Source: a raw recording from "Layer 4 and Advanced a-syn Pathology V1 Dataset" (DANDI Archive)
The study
Mice had alpha-synuclein preformed fibrils (PFFs), which seed Lewy-like aggregates, injected into primary visual cortex (V1), and neuronal calcium was imaged there in vivo to follow layer 4 activity 3-6 months after injection, and activity at an advanced stage in another mouse line.

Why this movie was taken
It is one of many recordings, a spontaneous activity run from live Scnn1a-Cre:GCaMP8s mouse 1238, 5 months after injection; the file does not say whether this mouse got fibrils or was a control. Two-photon imaging of GCaMP8s, a calcium indicator mainly in layer 4 excitatory neurons; it brightens when they fire and does not label aggregates. Left: fluorescence, fixed contrast. Right: same field, dF/F against each pixel's 30th percentile in this clip, 0% (black) to +62% (white); fine speckle is noise, embossed edges are tissue motion. Excerpt of 600 of 3000 raw frames (10 per s), 4 averaged per movie frame: 150 frames, 0 to 59.6 s. Frames rigidly aligned and smoothed; bleaching not corrected. Scale not recorded; orientation may be rotated or mirrored. No stimulus times given.

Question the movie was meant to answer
Which cells, if any, change in calcium signal during this spontaneous run, when, and are changes isolated or shared?

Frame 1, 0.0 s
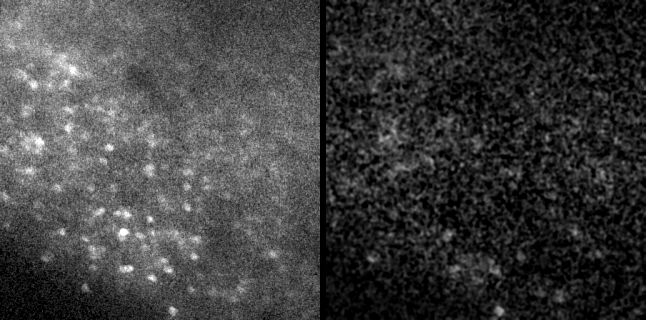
The labelled cells are mainly layer 4 excitatory neurons of mouse primary visual cortex. In a healthy circuit they receive visual input from the thalamus, amplify it through connections with one another under local inhibition, and pass it largely to layer 2/3. Firing opens voltage-gated calcium channels, and the calcium that enters binds GCaMP8s, so a brightening soma reports recent spikes. Fibrils seed misfolding of the neurons' own alpha-synuclein, a presynaptic protein, which could alter synaptic drive. This clip cannot test that alone, because the animal's treatment is unknown and aggregates are unlabelled. It can show whether ongoing activity, with no stimulus times given, arises in single cells or is shared.

The circuit starts out mostly quiet. Dozens of compact somata stand out in a loose band of clusters amid diffuse fluorescence, probably from neuropil and out-of-focus cells, but their steady brightness may reflect indicator expression or resting calcium as much as firing. Against each pixel's own baseline, most of these cells barely differ from noise. A few scattered somata and a faint patch within the lower cluster are modestly raised, the clearest being an isolated cell beyond that cluster near the field's edge. These may be weak or decaying transients; one frame cannot say which.

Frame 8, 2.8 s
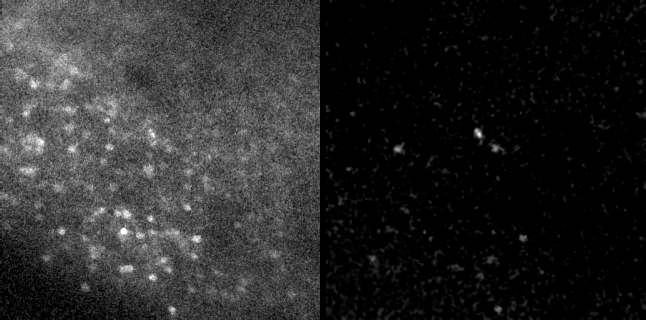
A few layer 4 neurons fire in overlapping but staggered episodes rather than as one burst. The isolated edge cell was not decaying as I suggested: it strengthens from 0.4 s and stays raised to about 2.0 s. A soma in the middle of the band rises at 0.4-0.8 s and fades after 2.0 s. A second, farther along the band, appears at 0.8 s, peaks near 2.0 s and is still active, and its close neighbour joins only at 2.4 s. GCaMP8s usually decays within a fraction of a second after brief firing, so elevations lasting over a second probably reflect repeated spikes. The late neighbour could share input with it, but one pairing cannot show that.

The diffuse signal, briefly raised at 0.4 s, falls across nearly the whole field by 2.8 s. Less activity in shared neuropil, perhaps from a shift in arousal, could explain this, but so could axial brain movement, which would also exaggerate the cells' fading.

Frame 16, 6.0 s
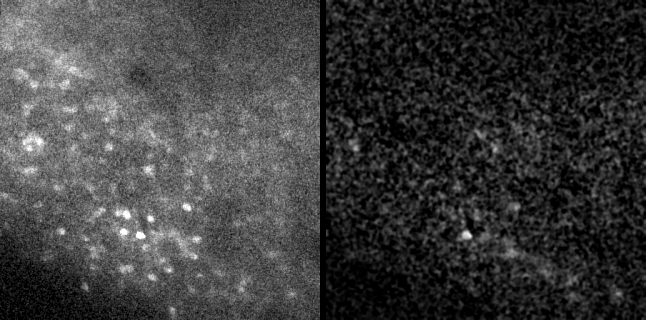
Activity shifts from the mid-band pair to the lower cluster, where several layer 4 neurons become active almost together. The pair dims sharply by 3.2 s, and its first cell stays weakly raised until about 5.6 s, more like tapering firing than the slow decay of one burst. At 4.8 s the lower cluster is near baseline. Its first soma rises by 5.2 s, and by 5.6 s three neighbouring somata are up at once. By 6.0 s that first cell dominates at about 50% above baseline while the other two have fallen back. It also brightens clearly in raw fluorescence, so a real calcium rise is likely.

A faint diffuse rise along the band beside the cluster accompanies this, perhaps from active dendrites and axons. A different cell at the field's far edge also begins to rise weakly. Together they suggest brief shared drive, from recurrent connections or thalamic input. Background also rises across the field at 4.0 and 6.0 s, which could mimic part of the diffuse signal, although resting somata keep their brightness at 6.0 s, giving no sign of a focus change. One active group does not establish synchrony.

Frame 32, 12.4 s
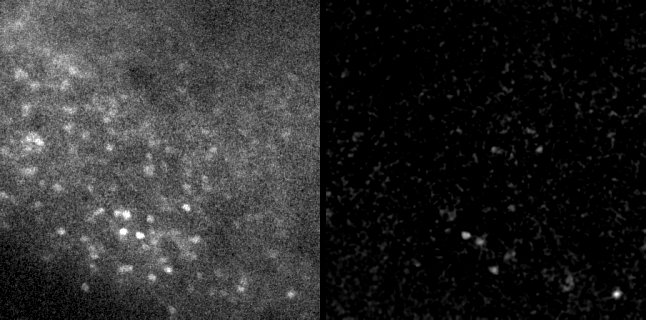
Layer 4 activity spreads from one dominant neuron into a loosely shared, sustained episode along the lower band. That neuron sags at 6.4-6.8 s, then is strongly raised from 7.6 to 11.2 s before falling by nearly half by 12.4 s. Its immediate neighbour joins at 8.0 s, and another lower-cluster soma stays modestly raised from 7.6 s onward. Others farther along the band peak at different times, around 8.4-10.4 s, while most cells outside it stay near baseline. The drive I called brief now looks more like several seconds of repeated firing, probably from common input or recurrent excitation among cells with different thresholds.

At the far end of the band, the edge cell that began to rise at 5.6-6.0 s is a different neuron from the isolated edge cell of the opening, which stays quiet here. It is strongly raised from 7.2 to 12.4 s with only a small dip at 10.4 s, and is highest at 10.8-11.2 s. It therefore takes part in the episode but outlasts the dominant neuron, so its drive is only partly shared.

The field-wide background falls at 7.2 and 11.2 s without silencing these cells, so it does not explain their rises.

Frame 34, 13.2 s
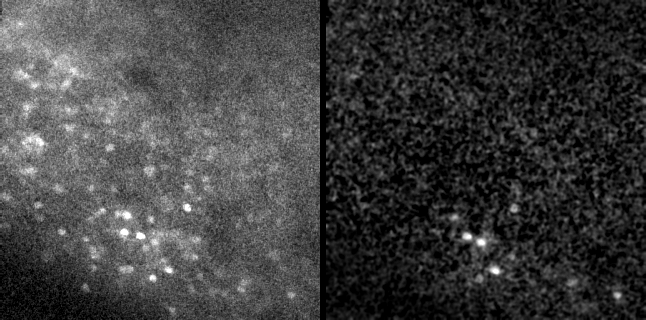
Three neighbouring layer 4 neurons in the lower cluster rise together, probably as a short renewed burst of the episode along the band. At 12.4 and 12.8 s all three are only modestly raised, at roughly 20-35% above baseline. By 13.2 s all three are compact and strongly raised at over 50%, while a few nearby somata rise more weakly. A rise within one 0.4 s step suits GCaMP8s reporting fresh spikes, perhaps from common thalamic drive or recurrent excitation.

The far-side edge cell does not follow, dropping by 12.8 s and staying only moderately raised, which supports its partial independence.

The synchrony still needs caution. Background lifts across the field at 13.2 s, adding about 5% to every cell, but the three gain more than this above their immediate surroundings. Resting somata show no wider loss of brightness than in other frames, so a focus shift is an unlikely cause. Three cells rising together once may be coincidence as easily as shared input.

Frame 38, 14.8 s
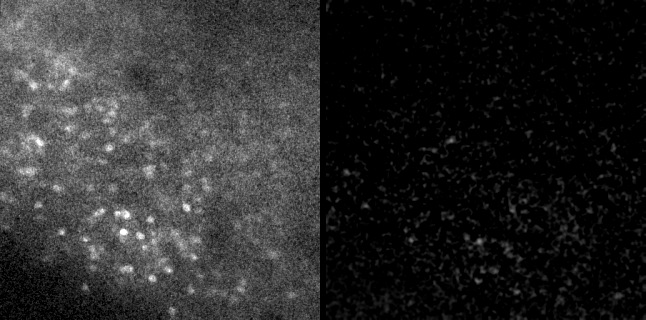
The shared burst in the lower cluster winds down, and two other layer 4 neurons fire briefly before the circuit returns to near baseline. The three co-active cells fall at different rates. One is clearly weaker by 13.6 s, the third fades by 14.0 s, and the middle one lingers faintly to 14.8 s, probably from a few extra spikes. The far-side edge cell also subsides.

Meanwhile a soma between the upper and lower clusters lights up at 13.6 and 14.0 s. Another, at the lower cluster's outer edge, is faint at 13.6 s and strong at 14.0 s. Both fall by more than half by 14.4 s, as expected after a short burst. Their overlap could reflect shared drive, but they are far apart and one coincidence cannot show it.

Background peaks at 13.6 s, then falls across the field by 14.8 s. Resting somata dim slightly with it rather than sharpen, so some of the cells' apparent decline is shared with the field, but each active cell falls much further than its surroundings.

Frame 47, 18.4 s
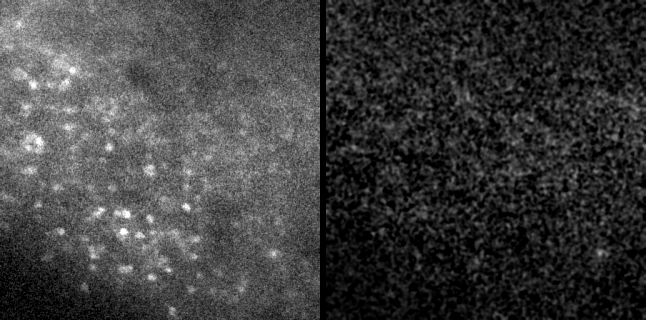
Layer 4 stays close to baseline for most of this interval, with no return of the shared lower-cluster burst. Only a faint patch of that cluster remains at 15.2 s, probably residual firing. A third isolated neuron, beyond the cluster but inside the field's margin and distinct from both earlier edge cells, becomes active on its own. It rises abruptly at 16.0 s, is highest at 16.4 s, falls to a weak level by 17.2-17.6 s and is modestly raised at 18.4 s. It rises while the cluster's cells stay weak, so its drive is probably its own. A faint streak beside it at 16.0 s could be one of its dendrites, but appears only then.

Diffuse signal rises by several percent across the field at 16.0 and 18.4 s with no matching burst in somata. Most resting somata keep their brightness or gain some in these frames, instead of a mixed set blurring, so movement into a different plane is not well supported. Shared neuropil input during a change in arousal, or a change in the light delivered or collected, would fit better and cannot be separated here. The isolated cell's second rise exceeds its surroundings by about 20%, so it is probably real though weak.

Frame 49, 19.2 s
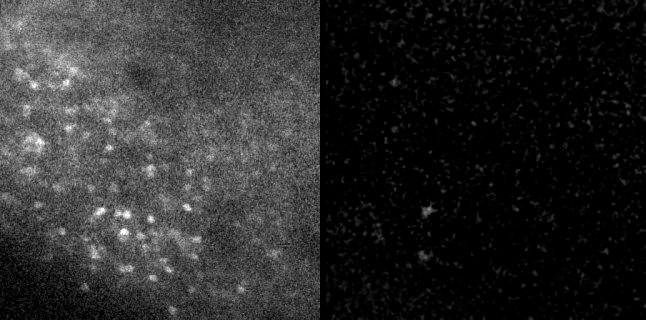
A few layer 4 neurons fire briefly as the diffuse signal falls. One lower-cluster soma is near baseline at 18.4 s, rises sharply by 18.8 s and is weaker but still raised at 19.2 s, consistent with a short run of spikes. An upper-cluster soma rises at 18.8 s too but has largely faded by 19.2 s, while a faint patch at the lower cluster's outer margin also weakens. Another soma deeper in the lower cluster appears, weakly, only at 19.2 s. These cells probably received scattered, weak drive rather than the sustained input behind the earlier episode, although the overlap at 18.8 s may include some shared input.

Their rises oppose the field-wide decline, so background does not explain them. The diffuse fall may be neuropil quieting or dimmer illumination. The isolated cell beyond the cluster falls to about half its 18.4 s level by 18.8 s and is at baseline by 19.2 s, so its second event was brief and weak.

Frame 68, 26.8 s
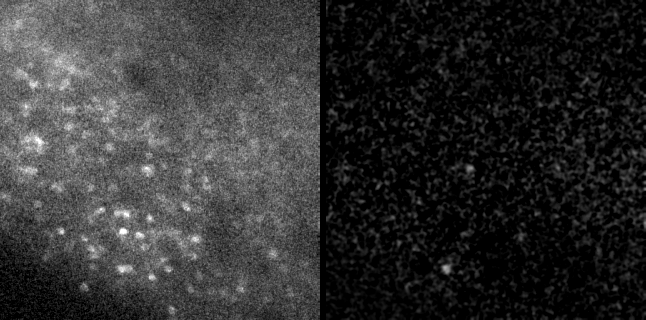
Layer 4 drifts from a weak, loosely shared episode into near silence, then two separated neurons become active. The lower-cluster soma that rose at 18.8 s remains modestly raised through 22.0 s. The deeper soma that appeared at 19.2 s is absent at 20.4 s and faintly back at 21.6 s. Several neighbours are also raised at 20.4-21.6 s, along with a cell beyond the cluster at 21.6 s, so the drive I called scattered may include some shared input. Nearly all are near baseline by 23.2-25.6 s, though two cells beyond the cluster stay slightly raised until about 25 s. Recurrent excitation was probably too weak to sustain wider firing.

From 26.4 s one mid-band soma and one deep in the lower cluster rise together, and both are clear at 26.8 s. Their overlap may be chance or common input. Diffuse signal is flat from 26.0 to 26.8 s, so background does not account for these two rises. It had been higher at 20.0, 22.0 and 23.6 s, when few somata were active, so field-wide brightness and somatic firing are separate here.

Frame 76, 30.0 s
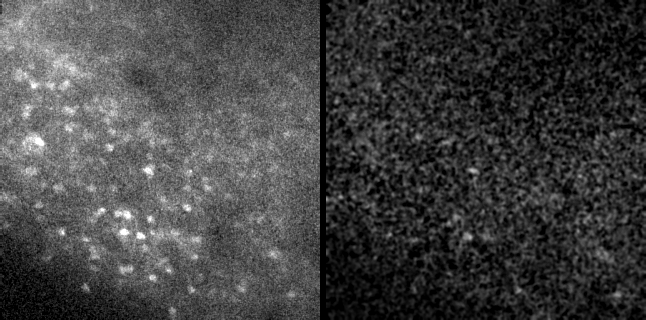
Layer 4 activity passes between single neurons here rather than recruiting a group. The deep lower-cluster soma stays raised at 27.2 s and fades to baseline by 28.8 s. The mid-band soma weakens at 27.2 s, returns by 28.0 s, is strongest at 28.4 s and remains clearly raised at 29.6 s. It peaks while the background is low, so its firing now looks more secure than I allowed at 26.8 s. Staying up for over a second probably means repeated spikes, driven by its own inputs since most neighbours stay quiet.

A separate neuron well outside the band is active at 27.2 s and fades by 28.4 s. As the mid-band cell declines, a lower-cluster soma brightens sharply by 29.6 s, in raw fluorescence too, and a cell near the field's edge is weakly raised. This overlap could be shared drive or chance.

By 30.0 s diffuse signal rises field-wide with an alignment shift, so a focus change may mimic neuropil activity and distort the cells' apparent fading.

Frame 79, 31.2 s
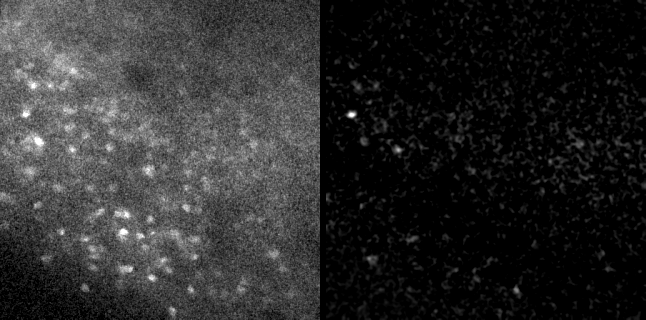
Layer 4 activity moves into the upper band, where three nearby neurons fire in overlapping but staggered runs. Two somata near baseline at 30.0 s rise together by 30.4 s. One stays strongly raised through 31.2 s, probably from repeated spikes, while the other is already faint by 30.8 s, as a third appears and holds to 31.2 s. The first and third also brighten in raw fluorescence, and both stay raised as the diffuse background falls steeply by 31.2 s, so these are probably real calcium rises. Shared input with different thresholds, or excitation passing between neighbours, could produce this timing.

The mid-band and lower-cluster cells active earlier fade by 30.8 s. A soma beyond the lower cluster rises at 30.4 s and declines, and another outside the band brightens with an elongated signal, perhaps a dendrite. The second upper soma's raw outline sharpens by 31.2 s, so a focus shift may exaggerate its decline and the diffuse fall.

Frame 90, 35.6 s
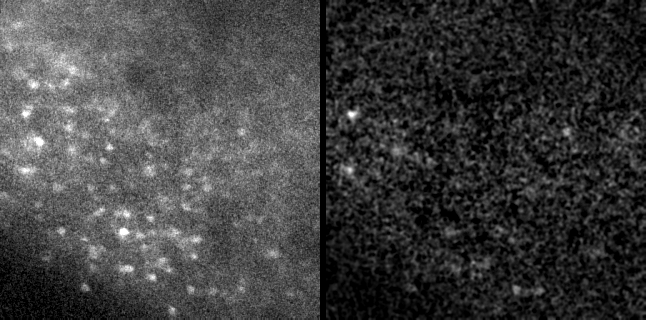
One upper-band layer 4 neuron keeps firing while others join it only briefly. The neuron that led the previous episode is strongly raised in every frame through 35.6 s, over five seconds since its onset. Its signal survives background lows at 31.6 and 34.0 s and highs at 32.8 and 35.6 s, so focus or neuropil changes are unlikely to explain it. GCaMP8s decays too fast for one burst to last this long, so repeated spiking is likely, although slow calcium clearance remains possible.

Around it, a small set of cells rises almost together at 32.4-32.8 s. The third upper neuron, weak at 31.6 s, peaks at 32.4 s and fades by 33.6 s. A lower-cluster soma jumps to its highest at 32.4 s, in raw fluorescence too, then tapers to weak by 34.8 s. A neighbour deeper in the upper band and a cell outside the band follow within 0.4-0.8 s and peak around 33.2 s. The 32.4 s rises come while background is only moderate, so some brief shared drive is likely, perhaps common input. At 35.6 s another soma near the persistent cell appears, but higher background makes weaker rises uncertain.

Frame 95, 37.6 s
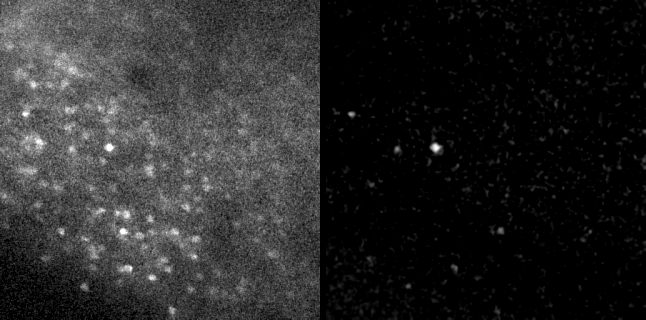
The upper-band layer 4 neuron's long run begins to fail as other cells fire around it, first several at once and then one at a time. That cell stays strongly raised through 36.8 s, weakens at 37.2 s and is at about half strength by 37.6 s. At 36.0-36.4 s a neighbour deeper in the band jumps, and the isolated edge cell of the opening, two cells outside the band and one at the lower cluster's margin rise modestly with it, suggesting brief shared input. The deeper neighbour tapers over more than a second, probably from a burst followed by a few extra spikes. As it fades, a third soma farther along rises abruptly at 37.2 s and is still strong at 37.6 s. It brightens clearly in raw fluorescence while background falls, making it the most secure rise here. This sequence could reflect excitation passing along the band, but independent inputs would look the same.

A lower-cluster soma also peaks at 36.8 s and quickly weakens. The soma that appeared at 35.6 s is already diffuse by 36.0 s. The steep field-wide fall by 37.6 s exaggerates these declines a little, and the 36.0 s group coincides with higher background, so its weakest members are uncertain.

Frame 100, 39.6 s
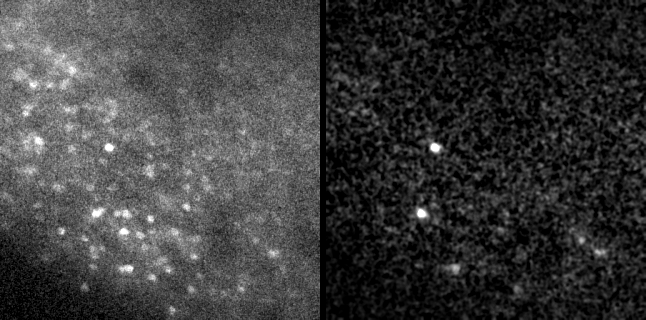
Two separated layer 4 neurons settle into overlapping sustained firing instead of handing activity on. The soma that rose at 37.2 s stays strongly raised through 39.6 s, over two seconds, so repeated spikes are likely. A lower-cluster soma joins it, faint at 38.4 s, strong by 38.8 s and still strong at 39.6 s. Both are bright in raw fluorescence and hold while background falls at 38.8-39.2 s, so these are probably real calcium rises. This weakens the picture of excitation passing along the band, since the first cell does not fade as the second starts. Common input or independent drive fits better.

Another lower-cluster soma is modestly raised throughout, while a weaker neighbour fades by 39.2 s. The isolated edge cell rises briefly, clearest at 38.4 s, and is gone by 39.2 s. Outside the band, a diffuse patch at 39.2 s gives way to two weakly raised, adjacent somata at 39.6 s. Shared local input is possible, but background rises with an alignment shift then, so focus change may contribute.

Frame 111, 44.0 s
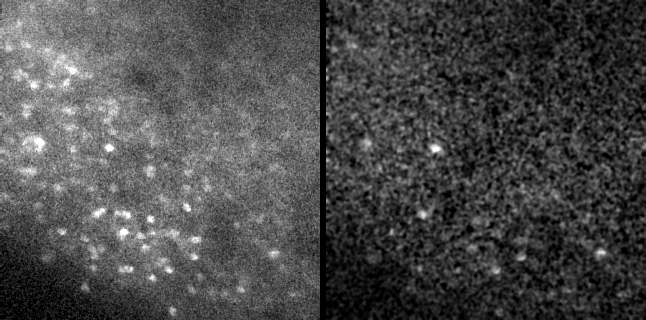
Layer 4 activity narrows to a few separated neurons that fire for seconds and then taper. The soma active since 37.2 s stays strong through about 43 s and is down by roughly a quarter at 44.0 s, nearly seven seconds of probable repeated spiking. Its lower-cluster companion holds near its peak through 41.6 s, eases from 42 s and is down by about 40% at 44.0 s. The two declines overlap more than they diverge, so common input with cell-specific adaptation or inhibition fits as well as independent drive, and one pairing cannot decide it.

Outside the band, one of the two weakly raised somata strengthens from 40.0 s and is strong at 40.4 s, when background is low, so my focus concern no longer explains its rise. This is the cell that fired alone at 16.0 s. It stays clearly raised to 42.8 s, then weakens modestly. Its partner now looks more like an elongated or diffuse signal, perhaps a dendrite.

Another lower-cluster soma fades after 40.4 s. By 44.0 s a few somata there are weakly raised, as is one near the upper band, building since 42.4 s. Diffuse signal is also climbing across the field, so the weakest rises are uncertain.

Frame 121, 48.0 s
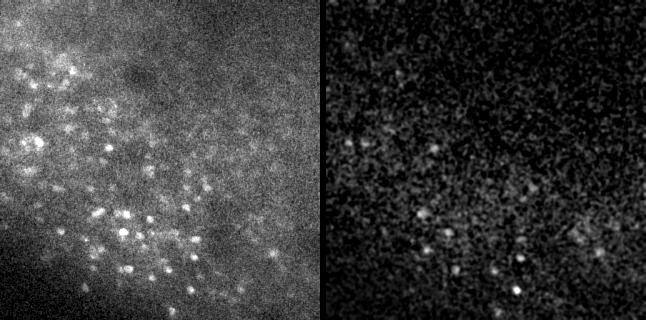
Layer 4 returns to loosely shared activity, with two partly different sets of lower-cluster neurons active in turn. Three separated somata there are raised by 44.8 s and stay up through 46.0 s, one of them building gradually, probably through repeated spikes. By 46.8 s they have dropped or nearly vanished, while two other somata are clearly raised; a third, faint then, peaks at 47.2 s. Shared drive reaching cells with different thresholds, or local inhibition shifting the active set, could explain this. The two sets are not strictly exclusive: one early cell fires strongly again at 48.0 s.

The soma near the upper band strengthens from 44.8 s and peaks at 46.0 s, surviving the background low at 45.2 s, so my focus concern no longer explains its rise. The cell active since 37.2 s falls by 44.8 s but stays moderately raised through 48.0 s, suggesting tapering firing or slow calcium clearance. Background falls again after 46.0 s, so a plane shift may exaggerate the changeover.

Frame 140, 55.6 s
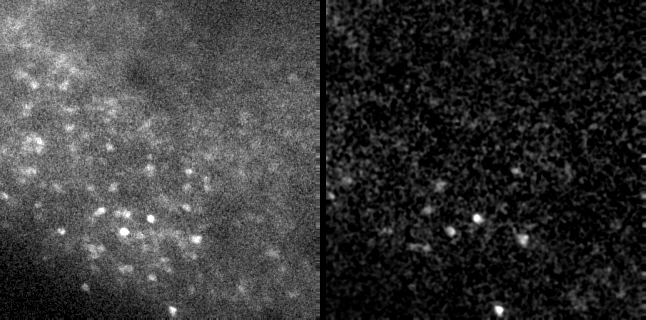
The loosely shared layer 4 episode reaches its widest point at 48.8-50.0 s, then contracts, and a partly new group becomes active. One lower-cluster neuron is strongest, near 50% from 48.8 to 50.4 s, but about a dozen others are raised with it by 20-45%, including members of both earlier sets and a cell outside the band. Roughly half have dropped out by 50.4 s and only a few remain by 53.2 s, when the leading neuron is still moderately raised, probably from repeated spikes that taper. Drive common to many cells, or recurrent excitation, could produce this breadth. The overlap is somewhat greater than chance timing predicts, but only if weak rises are counted.

From 52.8 s the tissue sits displaced sideways, perhaps because the animal moved. A close neighbour, moderately raised at 52.8-53.2 s, dips and is intense by 54.4 s, together with the isolated edge cell of the opening, quiet for most of the time since. Both stay strong at 55.6 s as background falls. Several scattered somata join at 54.4 s but mostly weaken, suggesting brief common input. The leading neuron drops out then and returns by 55.6 s, alongside a cell at the cluster's margin, so recruitment is staggered.

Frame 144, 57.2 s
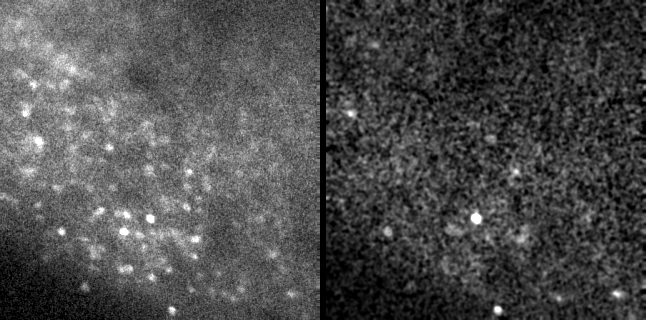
One lower-cluster layer 4 neuron tapers and then fires strongly again, while its partners mostly fall away. The close neighbour recruited at 54.4 s weakens by 56.0 s and recovers from 56.4 s to about its 55.6 s strength at 57.2 s, in raw fluorescence too, probably a fresh run of spikes after a partial pause. The edge cell of the opening also dips around 56.4 s and recovers but stays strong, so the two may share some input. The returning first neuron and the marginal cell do not follow: both are diffuse and weak by 57.2 s, suggesting cell-specific drive, adaptation or inhibition.

Two other neurons, one on the cluster's far side and one near the field's far edge, active in the 7-12 s episode, appear by 56.4 s and persist, before background climbs, so their rises are probably real.

The upper-band neuron that fired from 30.4 s is raised again at 57.2 s, by about a third above its immediate surroundings. The climbing background, near its highest in the clip, cannot account for that difference. Resting cells vary slightly more than usual in this frame, however, so a small change of plane could have exaggerated the response.

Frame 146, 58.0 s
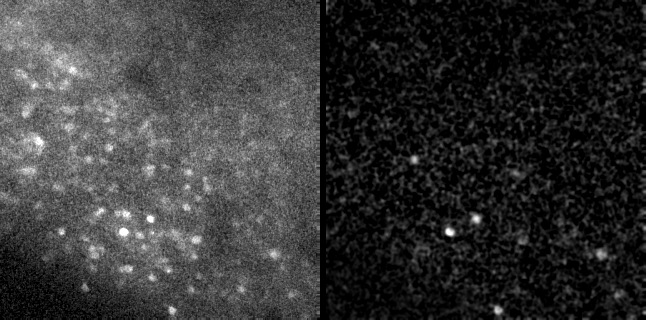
Firing in the lower cluster passes from one layer 4 neuron to its close neighbour, with a period of overlap. The main neuron stays strong at 57.6 s and weakens by 58.0 s. The neighbour, the earlier leading neuron that was diffuse and weak at 57.2 s, rises sharply by 57.6 s and is the strongest cell by 58.0 s. Local inhibition or adaptation could favour this exchange, but independent inputs would look similar.

Two other neurons, one between the upper and lower clusters and one outside the band, emerge at 57.6 s and are clear at 58.0 s. Both brighten in raw fluorescence, as does the neighbour, while background falls steeply, so these are probably real calcium rises. Staggered shared input is possible.

The edge cell of the opening holds, then weakens. The main neuron's recovery outlasts the background peak, making fresh spiking likelier. The upper-band neuron declines in steps over 0.8 s, still about 20% above its surroundings at 57.6 s, as it would after a brief burst, so its response is now more credible than a one-frame shift of plane.

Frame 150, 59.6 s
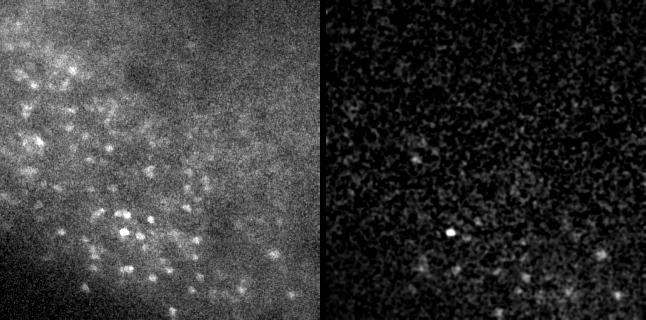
The lower cluster's output narrows to one dominant layer 4 neuron. The neighbour that took over at 58.0 s strengthens at 58.4 s and stays intensely raised to 59.6 s, through the background low at 58.4 s, so sustained spiking is likely. The former main neuron tapers steadily, still moderate at 58.4 s, weak by 58.8 s and near baseline by 59.6 s. Its decline takes over a second and overlaps its neighbour's firing, which favours adaptation or loss of its own input over abrupt inhibition by that neighbour.

A soma on the cluster's far side flares at 58.4 s and fades, while the cell outside the band peaks near 58.8 s. By 59.6 s another near the field's edge strengthens and several marginal somata rise weakly with diffuse local signal, perhaps shared input.

Across this clip, small, changing sets of cells were active, some for seconds. The loose overlap was widest near 49 s, when about a dozen cells were raised, but there was no secure population-wide burst. Without knowing the treatment, this sparse pattern cannot be attributed to alpha-synuclein pathology.

